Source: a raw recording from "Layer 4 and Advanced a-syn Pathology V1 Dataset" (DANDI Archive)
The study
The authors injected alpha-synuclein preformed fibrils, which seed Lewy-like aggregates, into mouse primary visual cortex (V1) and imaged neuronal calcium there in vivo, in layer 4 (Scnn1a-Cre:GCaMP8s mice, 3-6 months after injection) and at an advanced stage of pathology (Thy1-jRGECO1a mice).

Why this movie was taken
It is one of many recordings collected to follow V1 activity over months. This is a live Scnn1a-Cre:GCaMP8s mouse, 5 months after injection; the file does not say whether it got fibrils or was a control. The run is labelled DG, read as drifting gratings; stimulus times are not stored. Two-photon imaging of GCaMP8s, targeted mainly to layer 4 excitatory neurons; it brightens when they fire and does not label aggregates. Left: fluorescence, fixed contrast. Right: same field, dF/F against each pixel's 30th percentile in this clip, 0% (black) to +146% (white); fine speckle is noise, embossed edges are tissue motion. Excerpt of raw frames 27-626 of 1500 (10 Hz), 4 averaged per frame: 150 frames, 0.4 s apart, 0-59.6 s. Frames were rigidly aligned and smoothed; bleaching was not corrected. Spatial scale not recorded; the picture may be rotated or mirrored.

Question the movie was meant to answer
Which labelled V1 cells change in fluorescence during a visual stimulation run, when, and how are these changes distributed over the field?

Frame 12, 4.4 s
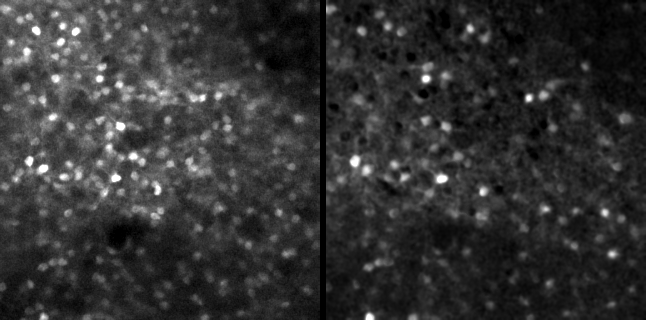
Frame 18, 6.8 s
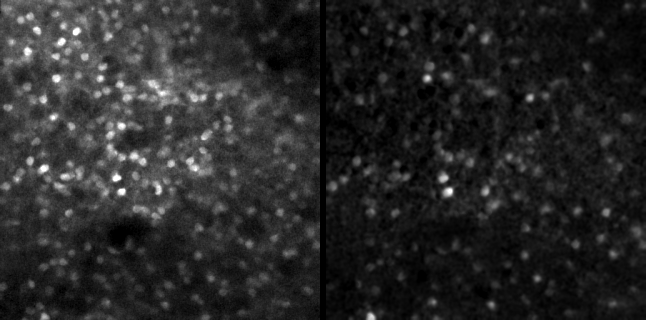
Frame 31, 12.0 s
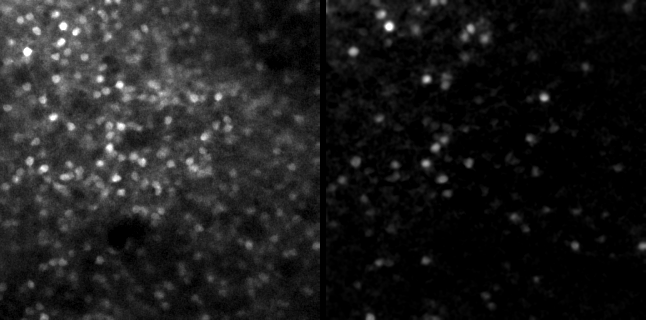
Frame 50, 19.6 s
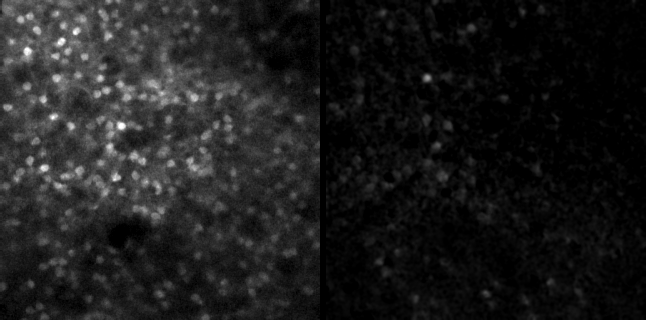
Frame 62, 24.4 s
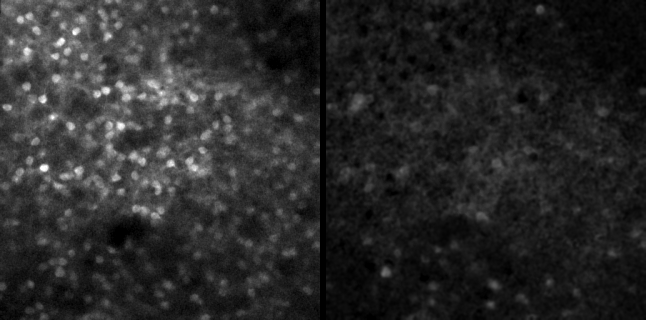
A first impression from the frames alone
Part of the 4.4-4.8 s ensemble seems to re-form at about 56.8-58 s, roughly thirteen 4 s cycles later. In the close-ups at 4.4-4.8 s, two adjacent left somata, a wide oval soma below the central gap and a soma at the upper left margin are raised together, with the bottom-edge neuron bright in the full field. At 56.8-58.0 s, signals at matching positions are raised together again: the left pair, the same wide oval, the corner soma and the bottom-edge neuron. The notes treat these as unrelated. Other members differ, so the repeat is partial, and some of these cells are active at other times too. The interval is close to 52 s. A cycling set of about thirteen 4 s conditions could bring back the same tuned cells, but this is a guess from one repeat. Spontaneous re-formation of an assembly through recurrent excitation is the alternative.

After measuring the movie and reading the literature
Five early-active neurons brighten together again later
Five visual-cortex neurons that were bright together in the first seconds were bright together once more near 57 s, a modest overlap whose size depends on the threshold, and one repeat cannot tell whether the visual stimulus or the cortex itself caused it.

Two needed tests cannot be run here: matching to the stimulus log, and similarity over all 1500 raw frames. The cause therefore stays open.

What is seen is limited but real. Five of five named cells are the same neurons early and late, within 0.4-1.9 px. In the less-clipped dF/F panel all five exceed half of their own maximum only at 2.0-2.4, 4.0-5.6 and 57.6-58.0 s. Their early maxima fall at 4.0-5.2 s, although the oval and bottom cells are high before that. Two of the five peak higher at other late times, and the bottom cell has another peak at 44.4 s.

Whether this exceeds ordinary re-use of active cells depends on the threshold. With correction for choosing among all windows from 20 s, shared cells are in excess at dF/F >15% (13 against 8.1, p=0.004) and >40% (5 against 1.3, p=0.008), but not at >20% (6 against 4.7, p=0.93) or >30% (5 against 2.4, p=0.15). An own-peak threshold gives chance (11 against 10.1). In favour of recurrence, only one of 98 windows from 20 s shares more top-20 cells with the early event. Against it, cells that rise early are not those that rise late (correlation about 0, or -0.1 without the five), and the late set resembles 53.6-54.0 s more. So a small subgroup recurs once; the whole pattern does not.

The field fluctuates at 3.93 s, with similar raw-frame phase in three of five other recordings, which suggests fixed stimulus timing; the other two lack a dominant 4 s peak. There is no similarity peak at 52 s (0.012), and thirteen-cycle similarity is negative when pooled. This clip has one usable cycle pair, and only a large injected repeat was detected, so the null is weak. A 20 s excess exists but was found while scanning lags.

Could processing have made it? Averaging four frames blurs order within 0.4 s but cannot create matching cells. Contrast clipping distorts left-panel amplitudes. The per-pixel baseline comes from this clip, and the field is brightest in the first 12 s, which enlarges the early set. The excerpt supplies just one 52 s interval. Axial movement is not excluded by a single plane.

The nearest paper opened, PMC8376248, already reports recurring V1 ensembles in spontaneous and grating-evoked activity. What is left is one example from recordings aimed at layer 4. Fibril treatment of this mouse is unknown, so nothing here concerns pathology.

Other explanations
(1) Same grating after 13 cycles (about 10%). The decisive test, the stimulus log over 1500 raw frames, cannot be run here. For: a 3.93 s field rhythm in the main movie with similar phase in raw frame number in 3 of 5 others. Against: no lag-52 s peak (mean similarity 0.012, against 0.061 at 44 s); main-movie cycle correlation at lag 13 is -0.14, one pair, p=0.77; it changes sign with assumed onset (+0.39, 0.01, -0.67, -1.00, -1.39 SD) and pooled lag 13 is negative at all 5 onsets. Power is poor: an injected 13-cycle repeat was detected only at the largest amplitude (p=0.015; 0.088 and 0.61 at lower ones). Lag 5 (20 s) has a pooled excess (p=0.0007 at one onset, 0.005-0.05 at the others; 11 lags by 5 onsets scanned, uncorrected), and lag 11 in main has p=0.013 uncorrected; neither supports 13. 
(2) Internally re-formed assembly (about 20%). For: 5-of-5 co-rise, corrected overlap at two thresholds. Against: one recurrence, rise-rise correlation near 0, stimulus drive not removed. The needed test, stimulus-free activity, is not available. 
(3) Movement or focus (about 5%). For: frame correlation lowest around 3-5 s and many cells dark in dF/F then; single plane, so axial shift is not excluded. Against: residual shift <=0.5 px, correlation >=0.91, cells rise at different times. 
(4) Neighbouring cells: rejected for 5 of 5.

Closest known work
PMC8376248 (opened, passages) is nearest: V1 ensembles, found by frame-to-frame similarity, are active repeatedly in spontaneous and grating-evoked sessions and over weeks. Same: partial reappearance of co-active V1 cells. Differs: layer 2/3, many activations, shuffled controls, known stimuli. Left as new: only a single example in recordings aimed at layer 4, in a fibril study with unknown treatment. PMC8397766 (opened, passages): 12 grating directions in order, 8 repeats, stable V1 grating responses with trial variability; its cycle is 6 s per direction. PMC8643497 (opened, passages): striatal fibrils, layer 2/3 somatosensory cortex, raised activity and whisking-linked correlation; no visual ensemble recurrence. PMC11015011 (not opened; abstract opening): V1 ensembles with activated and inactivated members.

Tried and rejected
Frame-lag similarity with per-cell circular shifts: rejected as a test because the null carries the shared rhythm and detrending edge effects; excesses at 46-52 s in several movies are not used. Rise-rise correlation on the left panel (0.01) was weakened by clipping, so it was repeated in the dF/F panel with three baselines. An earlier reading that only the left pair peaks at 4.4-4.8 s was an effect of left-panel clipping and is withdrawn. No successive duplicate frames.

